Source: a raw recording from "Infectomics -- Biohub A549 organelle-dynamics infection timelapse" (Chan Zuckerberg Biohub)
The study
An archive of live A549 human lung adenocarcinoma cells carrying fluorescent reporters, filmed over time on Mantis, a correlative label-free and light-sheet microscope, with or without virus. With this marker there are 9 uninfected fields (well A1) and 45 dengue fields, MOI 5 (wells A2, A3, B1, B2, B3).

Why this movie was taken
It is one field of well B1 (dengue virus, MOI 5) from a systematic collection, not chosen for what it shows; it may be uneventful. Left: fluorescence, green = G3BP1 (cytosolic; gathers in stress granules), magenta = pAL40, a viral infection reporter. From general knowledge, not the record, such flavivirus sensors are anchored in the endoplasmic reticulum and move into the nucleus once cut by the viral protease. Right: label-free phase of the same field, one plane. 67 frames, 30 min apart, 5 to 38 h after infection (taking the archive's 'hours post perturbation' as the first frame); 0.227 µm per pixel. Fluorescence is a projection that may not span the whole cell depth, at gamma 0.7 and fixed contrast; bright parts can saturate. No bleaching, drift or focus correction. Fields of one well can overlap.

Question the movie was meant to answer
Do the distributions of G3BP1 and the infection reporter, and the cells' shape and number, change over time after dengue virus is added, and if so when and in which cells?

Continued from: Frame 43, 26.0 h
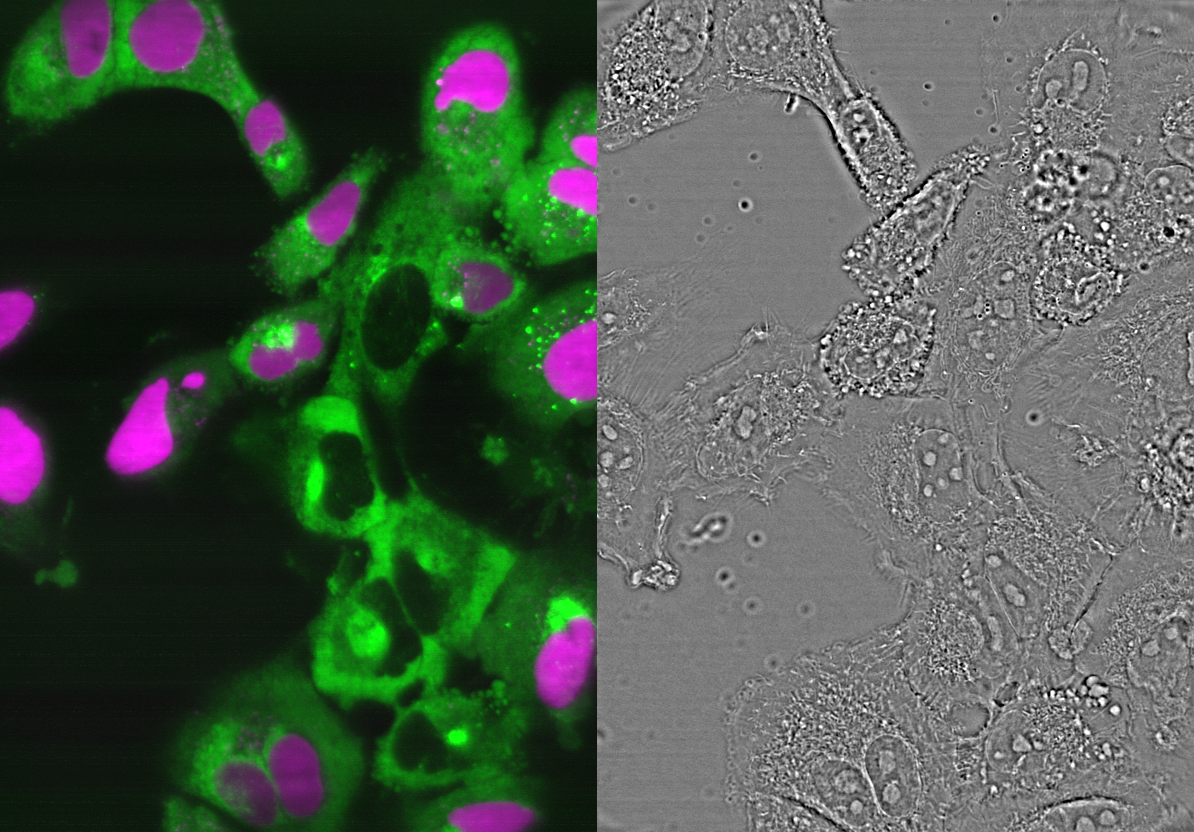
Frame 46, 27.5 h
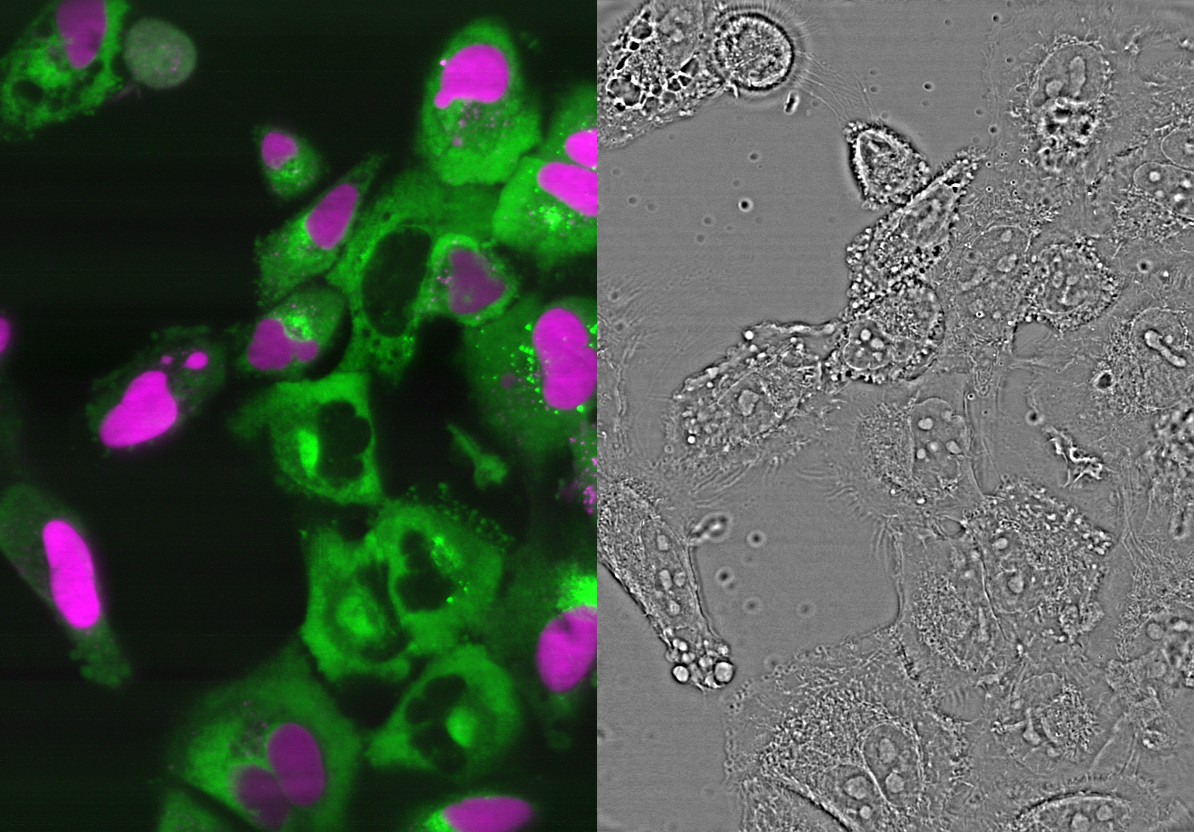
A reporter-positive cell at the top most likely enters mitosis, so some cells still divide more than a day after infection. Its nucleus holds reporter at 26.5 h, but by 27 h the cell has contracted and reporter and G3BP1 mix throughout it. By 27.5 h it is a smooth sphere on retraction fibres, which favours mitosis over death, though no daughters have formed yet. Its neighbour becomes vacuolated by 27 h: round spaces exclude G3BP1 and match large phase vacuoles, while its nucleus keeps reporter. Swollen ER or endosomes are possible; flaviviruses can cause vacuolation elsewhere, but the cause here is unproven.

On the left, a thin reporter-filled bridge at 26.5 h shows that the nuclear body had not fully separated at 26 h. A second, smaller body appears by 27 h as the cell draws in and blebs. Continued nuclear budding is likely, but early apoptotic fragmentation is now harder to dismiss.

The bottom reporter-dark cell re-spreads as its compact G3BP1 body softens into a broad patch, supporting recovery and probable condensate disassembly.

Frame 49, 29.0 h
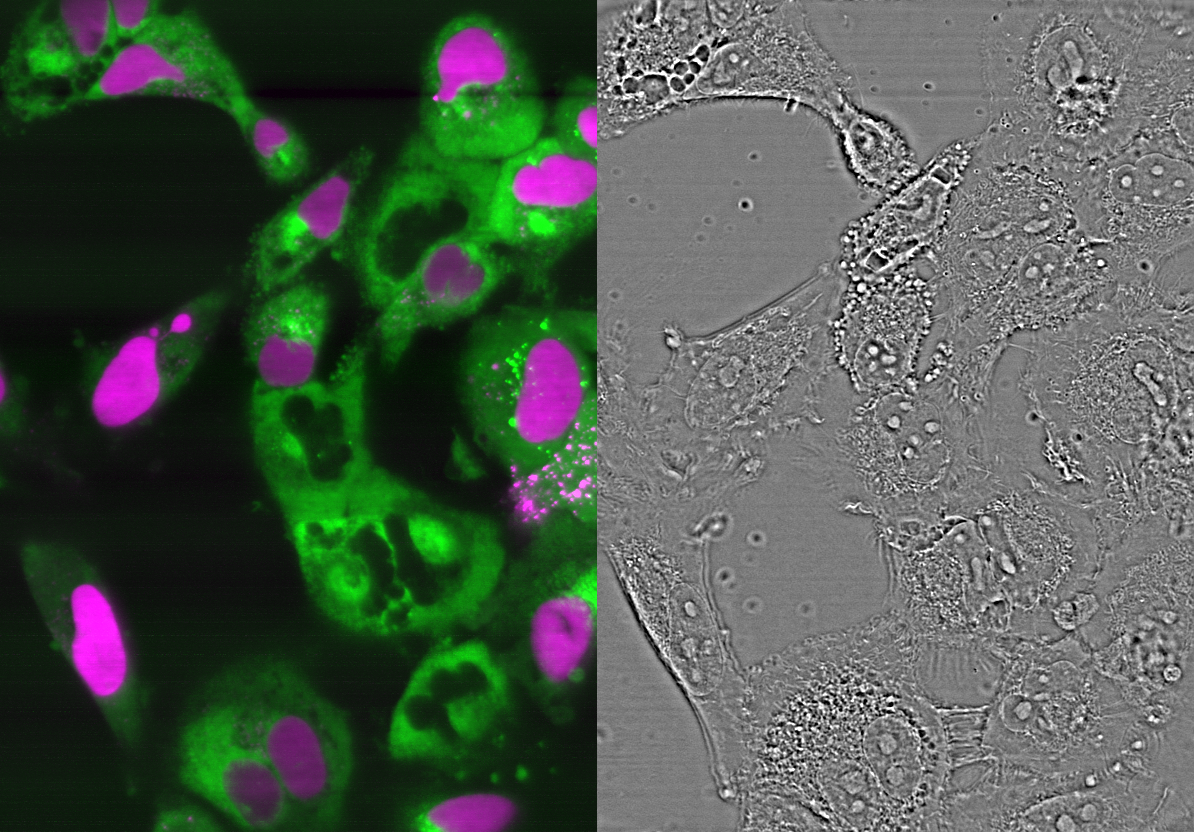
The rounded cell at the top completes mitosis, settling the call I left open at 27.5 h. By 28 h the sphere has given way to flattening daughters, probably two, beside the vacuolated neighbour, with reporter back in their nuclei, as re-import predicts. One daughter then stretches to regain contact, by 29 h, with the small cell its mother had touched before rounding, itself a daughter of the 20 h division.

On the left, the cell with nuclear bodies loses its blebs and spreads a thin, elongated body. Both bodies persist, filled with reporter and strung close to the nucleus, so tethered nuclear buds are now much likelier than apoptotic fragmentation.

In the reporter-dark lobed cells, G3BP1 condensates mostly loosen: the upper cell's bright patch breaks into fine dots by 28 h and is weaker by 29 h. Disassembly is likely, though the nucleus also reshapes. By 29 h, round G3BP1-free spaces line the contact between the lower two; vacuoles, gaps or nuclear lobes are possible. The right-hand reporter-positive cell keeps its granules, and a cell packed with bright reporter puncta, perhaps lysosomes or aggregates, spreads in beside it. The large binucleate cell turns coarsely granular around its nuclei in phase, perhaps from vesicle accumulation, without obvious reporter gain.

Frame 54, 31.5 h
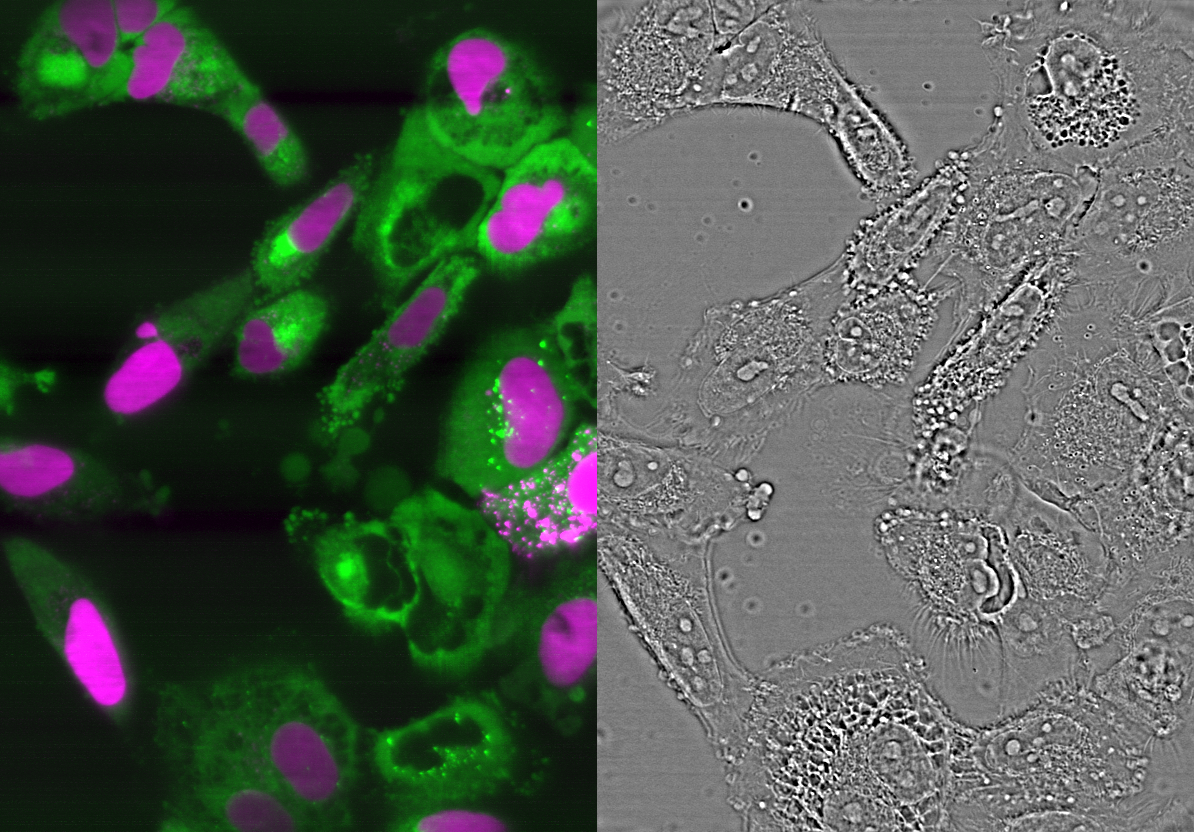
A reporter-dark cell dies here. The upper lobed cell is still spread at 29.5 h, but by 30 h it has collapsed onto retraction fibres, pushing out large G3BP1-filled blebs. By 30.5 h only pale spheres and refractile debris remain. Violent blebbing followed by membrane failure is likely. Its G3BP1 had stayed mostly diffuse. Because it carried almost no sensor, the lack of nuclear reporter does not show it was uninfected: infection, bystander stress or an unrelated cause all remain possible.

The bottom reporter-dark cell condenses G3BP1 again: discrete bodies appear around its nucleus by 30 h and sharpen through 31.5 h, consistent with renewed stress-granule assembly.

Vacuolation shifts between cells. It recedes in the top cell that had been vacuolated since 27 h, but the large binucleate cell's granular cytoplasm becomes a honeycomb as its G3BP1 dims, and the upper-right cell vacuolates abruptly by 31.5 h. Their nuclei were already reporter-positive, but the cause is unproven.

The pair cell's nucleus splits into apparent lobes around its G3BP1 cluster at 31 h, then regains a smooth outline, favouring reversible deformation over fragmentation.

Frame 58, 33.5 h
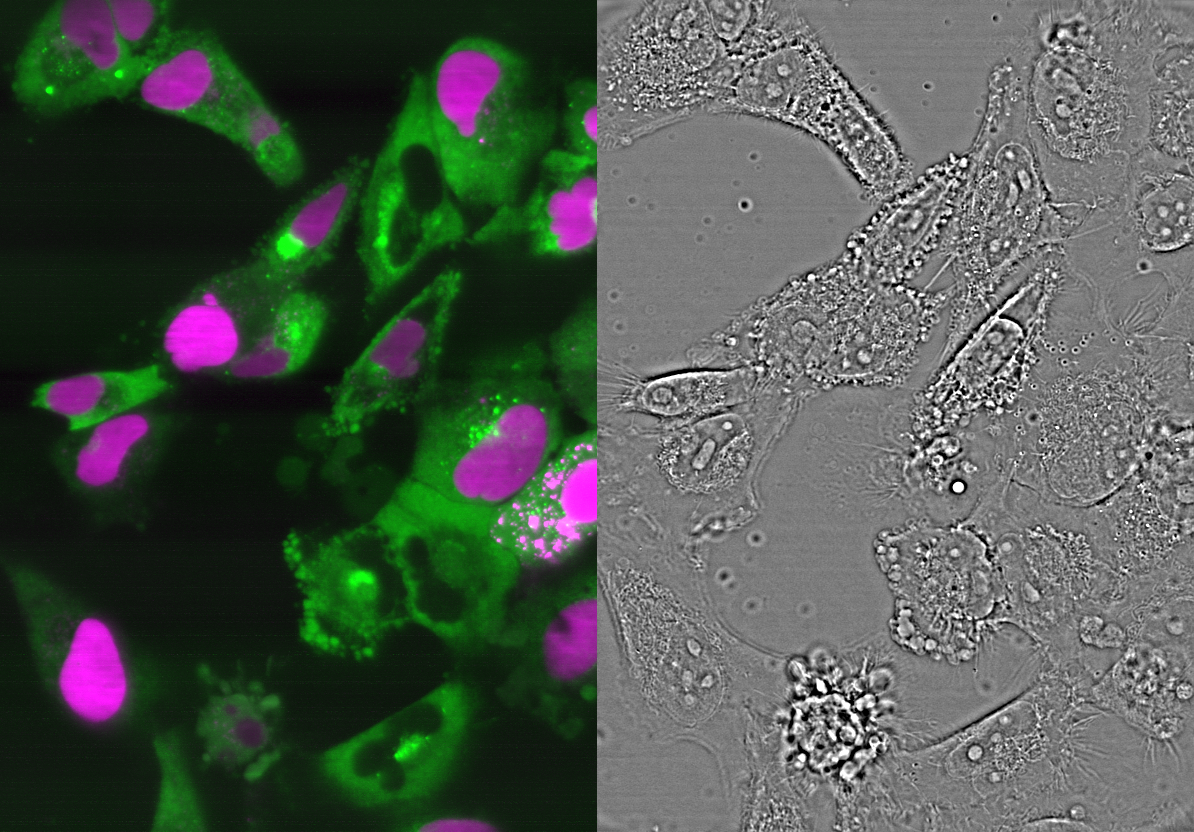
The large binucleate cell dies, giving its earlier vacuolation and G3BP1 loss a likely outcome. It stays spread with a honeycombed cytoplasm through 32.5 h, then collapses by 33 h into a ball of blebs around reporter-positive nuclear material. By 33.5 h G3BP1 and reporter have faded while the blebs remain refractile, so violent contraction followed by membrane leakage is likely. Its nuclear reporter was moderate and did not obviously surge, so a viral cause stays unproven.

Vacuolation alone does not commit a cell to death: the upper-right cell, equally vacuolated at 32 h, clears most of its vacuoles by 32.5 h and re-spreads with its nuclear reporter intact.

The bottom reporter-dark cell's scattered G3BP1 bodies gather into one juxtanuclear clump from 32.5 h, consistent with granule transport and coalescence. The remaining left lobed cell keeps its large G3BP1 body but blebs increasingly. A G3BP1-rich cell migrates in from the left, so the field's cell number reflects movement as well as death.

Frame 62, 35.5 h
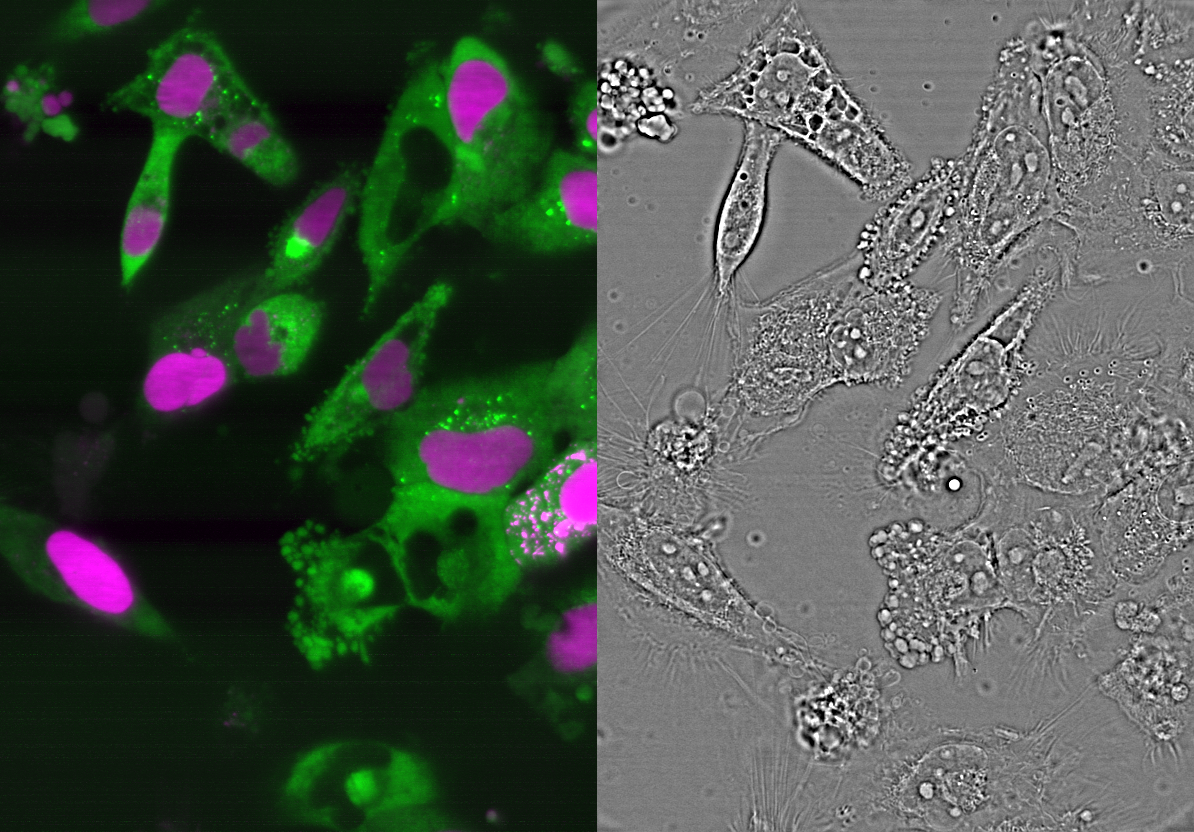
Two reporter-positive cells die here, by visibly different routes. At upper left, a cell holding G3BP1 bodies, probably the one vacuolated at 27 h, contracts onto retraction fibres at 34 h. By 34.5 h it is a ball of refractile blebs with reporter in separate round bodies, which suggests apoptotic nuclear fragmentation. If it is the same cell, clearing its vacuoles did not save it. On the left, the cell beneath the G3BP1-rich migrant still has a filled nucleus at 34 h. By 34.5 h its reporter has spread through a shrinking cell, and a ghost with one large bleb fades by 35.5 h. Nuclear leakage before plasma membrane failure is likely. Neither nucleus surged beforehand, so a viral cause remains unproven.

The migrant survives, pulls away and by 35.5 h reaches the surviving top cell, a daughter of the 27.5 h division. That daughter now vacuolates in its turn from 34.5 h, its nuclear reporter retained.

Fine G3BP1 dots become clearer from 34.5 h around the intense nucleus with the bud, so the brightest cells may not be exempt from condensation. In the bottom reporter-dark cell, the elongated clump rounds into one smooth body by 35.5 h; coalescence is plausible, but so is cytoplasm in a nuclear fold.

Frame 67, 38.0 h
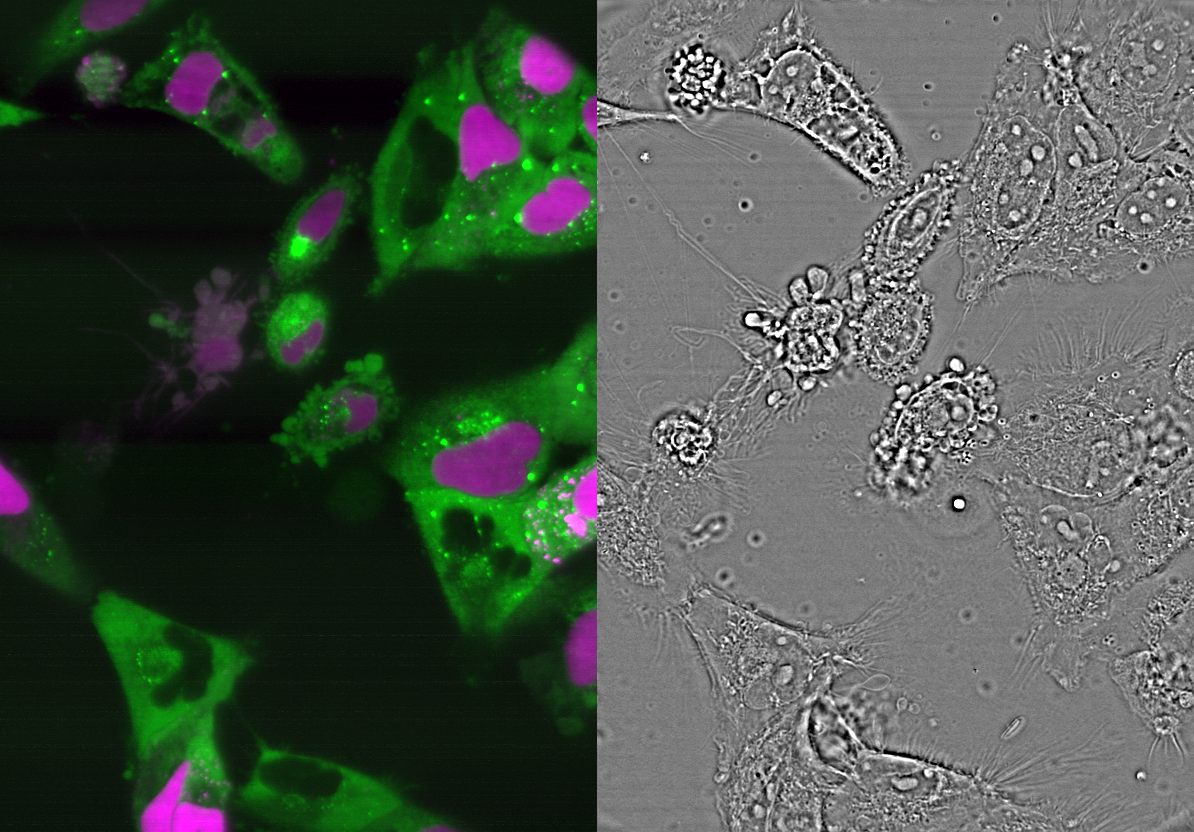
The strongly reporter-positive cell with the nuclear bud dies abruptly. It is still spread at 36.5 h, its nucleus newly indented, but by 37 h it has collapsed into blebs; nuclear reporter then falls from near saturation and spreads faintly through the remnant and its retraction fibres. Nuclear leakage and membrane failure are likely. Earlier deaths included dim and reporter-dark cells, so reporter level alone does not predict death.

Two neighbours contract as well. The elongated former upper-right daughter, the first cell with lasting G3BP1 bodies, draws up into a heavily blebbed body from 36.5 h, and the pair cell beside the dead one rounds by 37 h. Both keep reporter in their nuclei at 38 h, so early death and reversible contraction are equally open.

Fine G3BP1 dots appear by 37 h around the brightest surviving left-hand nucleus and persist, so intense reporter does not preclude condensation. The right-hand reporter-dark lobed cell also gains many scattered bodies.

The blebbing left lobed cell instead recovers: it separates from that neighbour at 36 h, loses most blebs and spreads beside the bottom cell. Its smooth G3BP1 body becomes a dotted ring in the nuclear hollow, while the bottom cell's vanishes by 37.5 h. I probably overcalled coalescence there: folded-in cytoplasm fits well, although disassembly remains possible.

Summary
Dengue protease made at the ER should release pAL40 into nuclei, while blocked translation initiation can condense G3BP1 into stress granules. At 5 h, G3BP1 was diffuse and nuclei held about half the reporter level of their cytoplasm. Nuclear reporter then climbed in non-dividing cells from about 7–8 h; the typical nucleus matched its cytoplasm near 9.5–10 h and exceeded it about 2.7-fold at 11.5 h, 5-fold at 13.5 h and 7-fold at 15.5 h. In three uninfected fields measured the same way this ratio stayed near 0.6–1.0 to 38 h, and two other dengue wells rose as this field did, so viral protease activity is the likely cause; a similar sensor began moving at about 8 h elsewhere (PMC9640912). Many divisions by about 12 h dispersed soluble reporter and re-formed nuclei regathered it, on top of this rise.

G3BP1 bodies persisted in one cell from 12.5 h, but abrupt, convincing condensation came at 18.5 h. It spread to neighbours from 19–20 h and, more weakly, to reporter-dark cells by 22 h. Bodies loosened, re-formed and disappeared during mitosis, as dynamic condensates would. About eight cells died or probably died, one at 14 h and the rest after 24 h, mostly by blebbing collapse or abrupt content loss. Survivors at 38 h include reporter-positive and reporter-dark cells.

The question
Largely yes for the reporter, partly for the rest. Reporter entered nearly all nuclei of cells that expressed it, from 7–8 h and clearly by 11.5 h. G3BP1 bodies followed hours later in a subset; granules are generally sparse in dengue-infected cells because the virus can suppress them (PMC5225315). Frames sampled from the uninfected fields showed only diffuse G3BP1 and marginal blebs, and filled up with cells. Here cells contracted, vacuolated and died mainly after 24 h (24.5, 25.5, 30–30.5, 33–33.5, 34.5 and 37 h), while the last division seen was near 28 h. Migration changes the count, so net loss cannot be assigned to death alone. The controls make a virus link likely for the reporter and plausible for granules and death, but viral antigen staining is needed to tie each cell's fate to its infection.

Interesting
1. The G3BP1-rich cells with lobed nuclei stayed reporter-dark throughout. They had almost no reporter in cytoplasm or nucleus at 5–8 h, so lack of sensor explains this; whether they were infected is unknown, and their granules and one death are uninformative about protease. Lobed nuclei in G3BP1-rich cells also occur in uninfected well A1, so lobing does not need virus. Staining for NS3 or dsRNA would show whether they were infected.

2. Vacuolation was not a fixed, immediate route to death. The upper-right cell cleared most vacuoles by 32.5 h, the binucleate cell died by 33 h, and a top cell vacuolated at 27 h probably cleared its vacuoles and died at 34.5 h. Reversible ER or endosomal swelling is possible; the compartment is unknown. ER and endosome markers, with protease or replication inhibitors, could test this.

3. An intensely reporter-positive nucleus budded from 25 h, and at least one bud persisted until the cell died near 37 h. Deformation during migration or a weakened lamina could explain this; I am fairly sure they were nuclear buds, unsure of a viral link. Lamin and DNA imaging, with actomyosin inhibition in infected and uninfected cells, would test it.

